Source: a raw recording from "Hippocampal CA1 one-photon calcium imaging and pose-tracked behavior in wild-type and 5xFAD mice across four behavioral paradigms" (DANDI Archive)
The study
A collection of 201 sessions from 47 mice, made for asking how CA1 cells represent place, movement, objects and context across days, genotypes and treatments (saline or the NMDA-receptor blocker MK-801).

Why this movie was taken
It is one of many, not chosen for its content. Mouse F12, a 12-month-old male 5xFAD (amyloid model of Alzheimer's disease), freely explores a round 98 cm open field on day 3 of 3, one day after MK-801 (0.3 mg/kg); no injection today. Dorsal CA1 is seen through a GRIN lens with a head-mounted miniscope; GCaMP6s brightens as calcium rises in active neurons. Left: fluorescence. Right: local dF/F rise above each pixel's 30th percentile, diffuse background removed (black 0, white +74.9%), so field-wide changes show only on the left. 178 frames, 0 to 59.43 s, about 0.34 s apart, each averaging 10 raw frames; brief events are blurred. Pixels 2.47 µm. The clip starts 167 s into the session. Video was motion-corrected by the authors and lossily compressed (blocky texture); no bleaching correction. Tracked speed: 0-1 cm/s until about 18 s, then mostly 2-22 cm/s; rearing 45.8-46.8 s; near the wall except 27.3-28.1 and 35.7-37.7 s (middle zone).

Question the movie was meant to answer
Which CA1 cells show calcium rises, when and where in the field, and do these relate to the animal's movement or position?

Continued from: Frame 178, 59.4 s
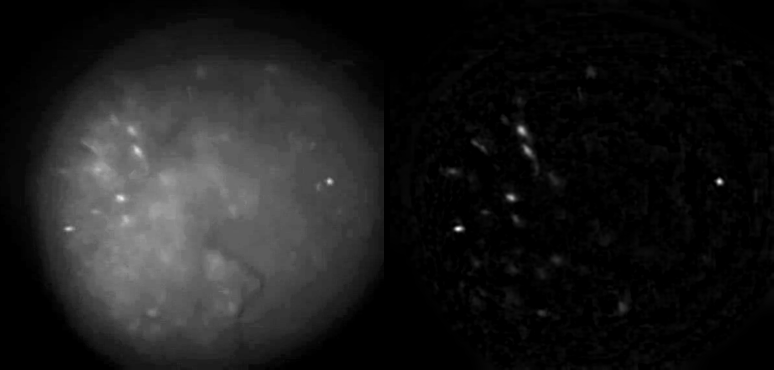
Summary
CA1 pyramidal cells combine CA3 and entorhinal input while local inhibition keeps firing sparse. GCaMP6s reports the calcium that follows spikes, and outlasts them. Here CA1 passed activity among small, changing sets of cells. At rest (0 to about 18 s), about two or three cells were active at a time and took turns: a soma and its processes flared by 8.4 s, and two neighbours changed independently by 12.1 s. As running began (19.5 s) more cells joined, about eight at a time on average afterwards, though some had also been active at rest. Diffuse fluorescence across the field rose with them, by up to about 25%, fell when the mouse paused at 30-32 s and peaked with its fastest run at 42-44 s. Bursts were staggered across cells, and most faded over a few seconds, as expected when firing falls. Sets also returned: many cells of 19-24 s were active again at 42-46 s, and an edge group of 33-36 s again at 50.5-53 s. One soma peaked just before the rear and again just after it; several others jumped during it.

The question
The movie answers this partly. It shows which structures had calcium rises and when, to about 0.3 s: the pair at 12.1 s, the soma at 30.6 s, the cluster at 42.3 s. Most lay on one side, perhaps because of expression or focus. Movement mattered at the population level: diffuse fluorescence followed speed in 2 s averages (rank correlation 0.89; 0.77 after movement began). The same measure gave 0.71 in another 5xFAD mouse and about 0.1 in one wild-type mouse, too few to compare genotypes, and optics or blood volume may contribute. Resting turnover shows that changing position is not required. Returning sets would fit repeated place fields, but position along the wall is not given, speed and heading changed too, and the mouse crossed the middle zone only twice and reared once. The movie cannot establish single-cell tuning, or effects of amyloid or MK-801.

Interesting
1. The opposite cell was steady at rest, rose from about 21.5 s, and climbed to about four times its resting signal by 52 s while its neighbour stayed nearly flat, so focus is unlikely. It could be an interneuron; most CA1 parvalbumin and somatostatin interneurons increase activity with running (PMC10808551). Yet it did not follow speed once the mouse was running, so a hyperactive cell is possible. Test it across many run-rest bouts with interneuron labelling, plaque staining and wild-type comparison.

2. Processes about 100 µm long or more lit with somata at 8.4, 16.1 and 23.5 s, and faded first. They are probably dendrites carrying back-propagating spikes or plateaus, with faster calcium clearance. Confidence is moderate, since overlap and focus can mislead. Test with sparse labelling and fast two-photon imaging of soma and dendrite.

3. Eleven of 18 cells active at 19-24 s returned at 42-46 s in broadly the same order, over a shorter time while the mouse ran faster. A repeated path through the same place fields is one explanation, common input another. Confidence is low to moderate, because the repeat was picked out by eye and scattered light mixes neighbours. Test against tracked position over the whole session, with source separation and shuffled controls.

